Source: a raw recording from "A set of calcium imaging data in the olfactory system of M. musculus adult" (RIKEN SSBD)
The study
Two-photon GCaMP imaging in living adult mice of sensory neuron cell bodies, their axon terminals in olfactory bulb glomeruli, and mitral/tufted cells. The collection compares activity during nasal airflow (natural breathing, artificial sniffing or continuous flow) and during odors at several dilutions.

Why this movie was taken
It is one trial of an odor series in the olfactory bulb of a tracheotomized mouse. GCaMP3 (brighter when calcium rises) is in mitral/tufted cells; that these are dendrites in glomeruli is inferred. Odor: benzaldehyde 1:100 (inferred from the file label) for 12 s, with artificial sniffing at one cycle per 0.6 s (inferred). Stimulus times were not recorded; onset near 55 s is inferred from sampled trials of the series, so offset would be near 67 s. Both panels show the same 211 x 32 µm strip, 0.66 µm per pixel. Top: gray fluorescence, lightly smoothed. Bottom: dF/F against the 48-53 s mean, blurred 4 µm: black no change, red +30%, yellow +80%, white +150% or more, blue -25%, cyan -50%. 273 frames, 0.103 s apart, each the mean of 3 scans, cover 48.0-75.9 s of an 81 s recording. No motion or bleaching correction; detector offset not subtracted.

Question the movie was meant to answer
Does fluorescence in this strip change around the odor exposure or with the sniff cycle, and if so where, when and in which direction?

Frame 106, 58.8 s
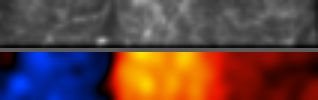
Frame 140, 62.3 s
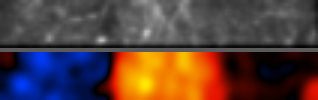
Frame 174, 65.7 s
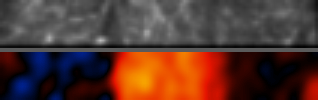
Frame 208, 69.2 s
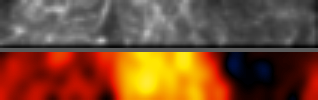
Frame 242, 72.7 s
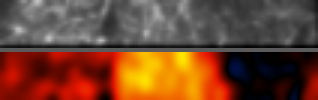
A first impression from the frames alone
The left territory escapes suppression while the middle glomerulus is at or above its odor-period level. Seen: from about 57 to 67 s the left territory sits about 6-10% low with little sniff rhythm. The far-end tuft is already near rest by about 62 s, so its dendritic calcium cannot account for the continued suppression. At 67.2-67.4 s the left territory recovers and swings again, while the middle rises to 70-84% and then holds 60-65%. Left suppression therefore follows the odor period, not the calcium level of either visible responding glomerulus. This weakens the notes' simple lateral-inhibition account. Inference: benzaldehyde may reduce the airflow-evoked or spontaneous activity of the left glomerulus's own sensory neurons (antagonism or inverse agonism). Alternatively, inhibition may follow the middle's sniff-locked input rather than its sustained calcium, or come from glomeruli outside the strip. Odor inhibition of sensory neurons is known, but acting on an airflow rhythm it would be a notable mechanism.

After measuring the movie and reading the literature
Odor quiets a neighbor's sniff rhythm, reversibly
In four of four trials in one mouse bulb strip, benzaldehyde shrank one patch's airflow rhythm and dimmed it, and the patch rebounded above its starting level when the odor should end although its responding neighbor stayed bright; the cause was not tested.

What would decide the cause cannot be run here: sensory-terminal imaging, receptor block, a blank trial and a map beyond this strip. What follows is therefore a measured pattern with an inferred mechanism.

The strip holds three territories, presumably mitral/tufted dendrites in glomeruli. In clean air only the left one clearly follows the artificial sniff, with about 10% amplitude. In four of four trials the first cycle after the far-right tuft's burst already shows a left swing of 4-7%, against 12-32% in all 44 pre-odor cycles. The mean sinks over about two seconds to -9 to -11%. About twelve seconds after onset the left recovers its rhythm and overshoots to +20 to +25%, while the middle stays high. The reader's description of the main movie is correct. All four trials share one field and odor, so this is not replication across animals.

The wording needs narrowing. The rhythm stays reduced to the end of the odor in 4/4 but is never abolished. The mean escapes gradually in 4/4, and late in the odor is clearly low in only 2 of 4.

Artefacts are unlikely. Rhythm maps have sharp borders that switch from left to middle and back, lateral drift is below 1 um, and averaging three scans would affect every period alike (inference for averaging). Axial shift is not excluded, and the excerpt gives only seven seconds of baseline.

Left suppression does not follow the middle's average calcium. But the middle has a sniff rhythm only during odor (13-18% against at most 3% otherwise), so its phasic drive shares the suppression's period. Inhibition driven by that drive, which the reader listed, remains open. Evidence against the middle as the source: its rhythm does not predict the left cycle by cycle within odor (-0.55 to +0.28), and its peak trails the left's by 0.15-0.19 s. Which recovers first at offset depends on the criterion, so I do not use an order.

Nearest opened paper is PMC8059884: about a fifth of glomerulus-odor pairs in awake mice are suppressed, usually with less glutamate, and receptor-level inhibition is among the possible causes. Suppression survives GABA-B block and is lost with APV+NBQX elsewhere. I favor inhibition between glomeruli (about 55%) over lowered sensory drive (about 27%).

What is left as new is reversible damping of an airflow rhythm, with rebound, beside a neighbor that stays high. The likely source paper, Iwata et al. 2017 (identified by citation), could not be read; the file name points to its Fig. 5 and S5, so it may already plot this. It is a tidy case of a known kind.

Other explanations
1. Benzaldehyde lowers L's own sensory drive (inverse agonism or antagonism of the airflow response), about 27%. For: rhythm falls in the first cycle in 4/4; PMC8059884 finds suppression usually with reduced glutamate in awake mice and names receptor-level inhibition as one possible cause. Against: partial escape during presumably constant odor in 4/4; adaptation could allow it. Untested: terminals not imaged.

2. Presynaptic (GABA-B or D2) inhibition of L's terminals, about 8%. Against: suppression survives GABA-B block in PMC8578712. D2 untested.

3. Measurement artefact, about 5%. Motion, focus, light spread, averaging. Against: rhythm maps with sharp borders, drift at most 1.2 display px, no frame repeats, no saturated M pixels after odor. Axial shift not excluded.

4. Weaker nasal flow during odor, about 5%. Against: M follows the same 1.67 Hz strongly in odor. Flow not recorded.

The reader's 'weakens lateral inhibition' holds only against inhibition proportional to M's mean calcium. It leaves phasic or off-strip inhibition, both of which the reader named.

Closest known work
Nearest opened: PMC8059884. Same: whole-glomerulus odor suppression in mitral/tufted tufts, 21% of glomerulus-odor pairs for calcium and 17% for glutamate in awake mice; receptor-level inhibition among the possible causes. Differs, in passages read: no loss and rebound of a clean-air sniff rhythm beside a neighbor that stays high after odor.

PMC8578712 (opened): suppressed tufts persist under GABA-B block, lost with APV+NBQX; no neighbor comparison in passages read.
PMC6597857 (opened): artificial inhalation, rare odor suppression at low rate, cites more at 2 Hz; no such offset dissociation in passages read.
PMC7378796 (opened): baseline sniff-locking in sensory and mitral/tufted cells; not odor suppression.
PMC6367436 (opened): sparse lateral inhibition by light; no odor.
PMC11908152 (opened): stronger excitation drives stronger suppression in subsets of glomeruli; no sniff rhythm in passages read.
PMC7335155 (opened): antagonism in sensory neurons, odor mixtures rather than airflow.
PMC3610170 (opened): sniff-locked mitral/tufted glomeruli.
Not opened, known from citations only: Iwata 2017, Inagaki 2020, Economo 2016.

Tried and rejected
- Whole-field motion as the rhythm: rejected, maps switch L to M to L with sharp borders.
- Lateral drift: at most 1.2 px, pattern correlation 0.84-0.94. Axial shift not excluded.
- Repeated frames: none; gray saturation at most 0.06%.
- Averaging and excerpting: averaging 3 scans to 0.103 s would cut a 0.6 s rhythm only slightly and equally in all periods, so it cannot make L lose it. Its frequency is 1.67 Hz in 4/4, as expected of the 0.6 s pump; an alias of a faster body rhythm is unlikely but untested on raw scans. The 48-75.9 s excerpt leaves only 7 s of baseline, so slow drift before odor and the end of the rebound are unseen. Blur and colormap affect amplitudes, not the gray-panel result.
- Indicator saturation as the reason M loses rhythm after odor: post mean (104-111%) lies below M's onset peak (133-157%) but near its late-odor sniff peaks (85-114%); R reaches 283-304%. Unlikely, not excluded.
- Bright process as the cause: masked, L core still dips 14-18% early and ends +27 to +37% (gray).
- Bright blob beside the border as a static reference: not static; it rises 17-24% in odor and stays up, so it cannot serve as a control.
- L suppression proportional to M's mean: rejected, correlation is positive over 57.5-75 s (0.70-0.91).
- Tracking M's rhythm cycle by cycle: not consistent within odor.
- M recovering before L at offset: criterion-dependent, withdrawn.
- Strict 'follows the odor period' for the mean: 2 of 4 trials only.

